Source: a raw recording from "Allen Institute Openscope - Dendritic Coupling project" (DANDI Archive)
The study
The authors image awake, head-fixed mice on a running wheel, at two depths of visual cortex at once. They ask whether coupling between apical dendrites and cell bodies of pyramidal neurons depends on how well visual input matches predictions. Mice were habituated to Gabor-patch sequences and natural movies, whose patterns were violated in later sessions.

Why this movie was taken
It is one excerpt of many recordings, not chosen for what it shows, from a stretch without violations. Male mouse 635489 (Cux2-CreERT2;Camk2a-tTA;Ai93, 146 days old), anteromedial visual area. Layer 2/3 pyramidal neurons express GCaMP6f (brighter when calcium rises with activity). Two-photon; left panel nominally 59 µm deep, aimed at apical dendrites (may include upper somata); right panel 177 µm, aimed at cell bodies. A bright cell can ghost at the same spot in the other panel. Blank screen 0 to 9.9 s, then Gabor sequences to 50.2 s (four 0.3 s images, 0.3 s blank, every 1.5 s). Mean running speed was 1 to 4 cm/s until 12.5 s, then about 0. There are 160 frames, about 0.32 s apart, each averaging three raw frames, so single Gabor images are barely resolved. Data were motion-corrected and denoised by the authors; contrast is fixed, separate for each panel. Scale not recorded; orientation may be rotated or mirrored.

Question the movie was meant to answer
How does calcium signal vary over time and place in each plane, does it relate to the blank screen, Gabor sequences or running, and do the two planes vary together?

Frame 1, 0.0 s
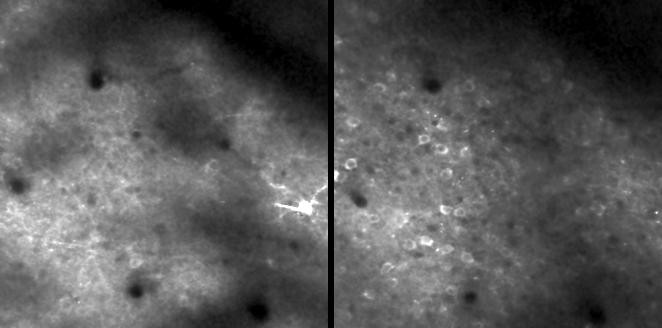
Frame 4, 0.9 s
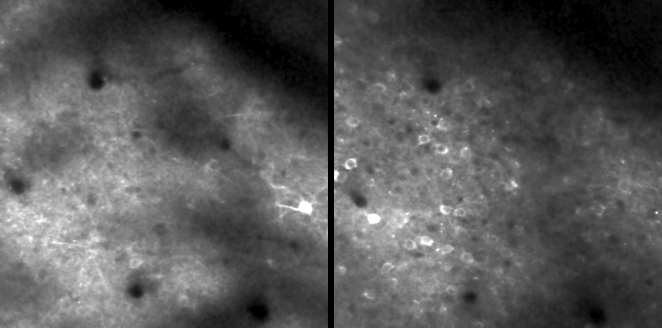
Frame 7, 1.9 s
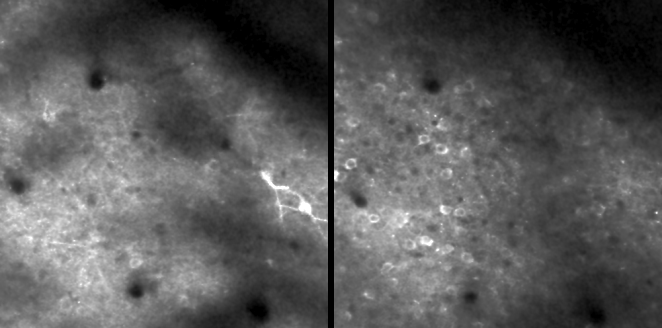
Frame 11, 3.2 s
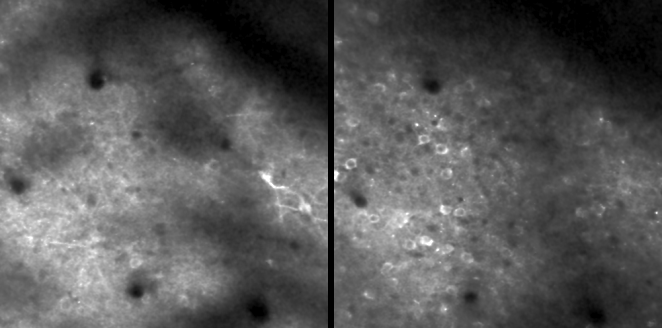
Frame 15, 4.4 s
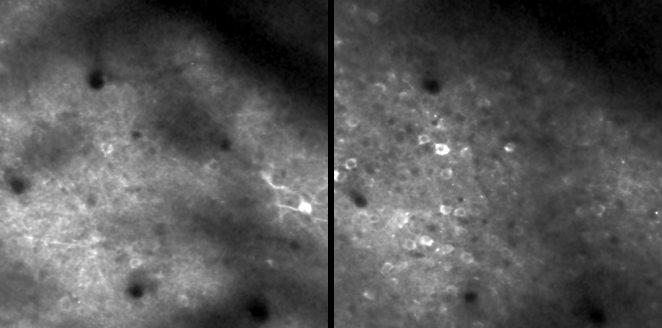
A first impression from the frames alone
One upper-layer neuron holds very high, fluctuating calcium for about 12 s, then recovers fully and returns to brief bursts. Seen: the soma is saturated at 0.0 s, nearly loses saturation at 3.2 s, refills by 4.1 s, dips at 10.7 s, refills by 12.0 s, fades to near the mesh by 16.7 s, then fires ordinary short bursts at 24.0, 39.4, 44.5 and 48.0 s. Established: a single GCaMP6f transient decays in about a second or less, so a 12 s plateau needs continued entry, store release or failed clearance. Inference: this is a reversible single-cell state (prolonged bursting or plateau) while neighbours stay sparse. Some GCaMP6 transgenic lines are known for aberrant activity, so a sporadic hyperactive episode is worth excluding. The fade coincides with the mouse stopping, but only once.

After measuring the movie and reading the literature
Bright neuron's "plateau" is largely clipped calcium bursts
A brain cell that seems to hold very high calcium for about twelve seconds is most likely firing repeated bursts whose tops are cut off by the display's brightness limit, although a smaller slow rise underneath cannot be ruled out without the raw data.

The decisive test, the raw unclipped trace of the cell body, could not be run here. What follows is the best reading of a clipped excerpt.

The bright cell in the shallow plane is a real neuron with dendrites, and its early brightness is real activity. The claim that it holds a 12 s calcium plateau and then recovers to an ordinary state is not supported.

The movie has one fixed brightness ceiling, and more than half the core is clipped for 9.8 s. In rim pixels that never clip, the plateau becomes a sawtooth with four clear peaks, near 0.3, 5.7, 7.6 and 11.7 s, and two smaller ones. Side processes pulse at several of the same times. Rebuilding the clipped core from its rim shortens the longest half-maximum stretch from 13.6 s to 3.2-5.4 s. The same holds in 3 of 3 cells across the six movies whose clipped cores stayed high for over 8 s.

Several measurements cut the other way. In this cell the rim follows the unclipped core only moderately (r 0.59-0.78) and exaggerates the 3.2 s trough. The rebuilt core still sits at 25-43% of its peak in the troughs. A weak, never-clipped ghost in the deep panel stays high for 12.3 s. When I clipped six other traces artificially, none reached 10 s at a 50% ceiling, near this cell's estimate, though three did at 30%. Some low-amplitude signals elsewhere last 6-10 s with little clipping. So clipping needs help from closely spaced bursts and a raised floor. Summation could supply that floor, but a slow component inside the soma is not excluded. I lowered my confidence to 75%.

The recovery is overstated too. From 35 to 50 s the cell is raised again, nearly reaching the ceiling at 48 s, while the mouse is still. The link to stopping is one coincidence.

Could the processing have made this? The display ceiling makes the flat top. Averaging three frames blurs only about 0.3 s; the authors' denoising may smooth further, but I could not measure it. The excerpt begins with the cell already bright, so its onset and true duration are unknown. Whole-field movement is at most 0.05 px; a purely local shift is untestable. A second cell's dendrites brighten as this soma dips.

The cell is quiet in 2 of 2 later movies of this mouse. Known aberrant activity in these lines is brief and widespread, unlike this one cell. Seen: clipping and bursts. Untested: spikes, calcium source and cause.

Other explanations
1) Genuine slow somatic component under the bursts (prolonged firing, store release, slow clearance). For: raised floor of 25-43%, the 12.3 s ghost, core tau 1.56 s versus rim 0.89 s after 11.7 s. Against: fast rim and branch decays, the steep fall to 3.2 s. Summation also predicts a raised floor, so these are not separated. About 17% as the dominant cause.
2) Transgenic aberrant activity: published events are brief, about 0.1-0.5 Hz and cover large regions; 1/7 Cux2;Camk2a-tTA;Ai93 mice. Here soma-mesh r has a median of 0.28 over 80 tiles but ranges from -0.5 to 0.71, so background co-variation is not excluded; no large flashes seen. About 3%.
3) Overexpressing or unhealthy cell: it dims later and gives fast transients; nucleus not resolvable while clipped. About 3%.
4) Focus shift: no whole-field change; a purely local shift is not testable. About 2%.
5) Crossing second cell: bright at 1.9-3.5 s while this soma dips (rim r -0.31, first 40 frames). It contaminates the region but does not make the plateau.
6) Glia: shape and pyramidal driver line argue against; no direct marker test.
7) Running: one coincidence with stopping; the later epoch is at 0 cm/s, and the rec_15985487 decline begins near 7-12 s while that mouse runs at 11-17 cm/s. Not testable with these counts.

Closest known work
Nearest opened: PMC5604087, aberrant activity in GCaMP6 lines, low incidence in the same genotype. Same: line and sensor. Differs: brief, widespread events. 
PMC4846379 (opened): GCaMP6f half-decay 0.43 s after 160 Hz in fly neuromuscular junction, and slower decay in nuclear-filled GCaMP6 cells. Same sensor; different preparation. 
PMC5742574 (opened): marginal layer 2 neurons fire faster than typical L2/3 cells in slice; possibly the same class by depth (inference), no in vivo imaging. 
PMC10860604, PMC10192216 (opened): same line and design, population level. 
PMC10060165 (opened): GCaMP kinetics and saturation, no such episode. 
PMC6974354 (not opened): L5 soma-dendrite transients. 
PMC3777791 could not be opened. 
Left as new: nothing established beyond this excerpt.

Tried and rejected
Deep-panel ghost as an unclipped copy of the soma: r 0.68 with the core after frame 60 and it misses later sharp bursts; poor timing proxy, but its slow decline counts against me. Non-negative deconvolution: R2 0.96-0.999 at every tau from 0.4 to 2 s, so it does not choose. Synthetic clipping: 0 of 6 traces reach 10 s at a 50% ceiling, which narrowed the claim. Single mesh patch (r 0.09) replaced by 80 tiles. Searches for prolonged single-cell plateaus: no match, and word matching makes that negative weak. Not done: raw trace, whole session, pupil.

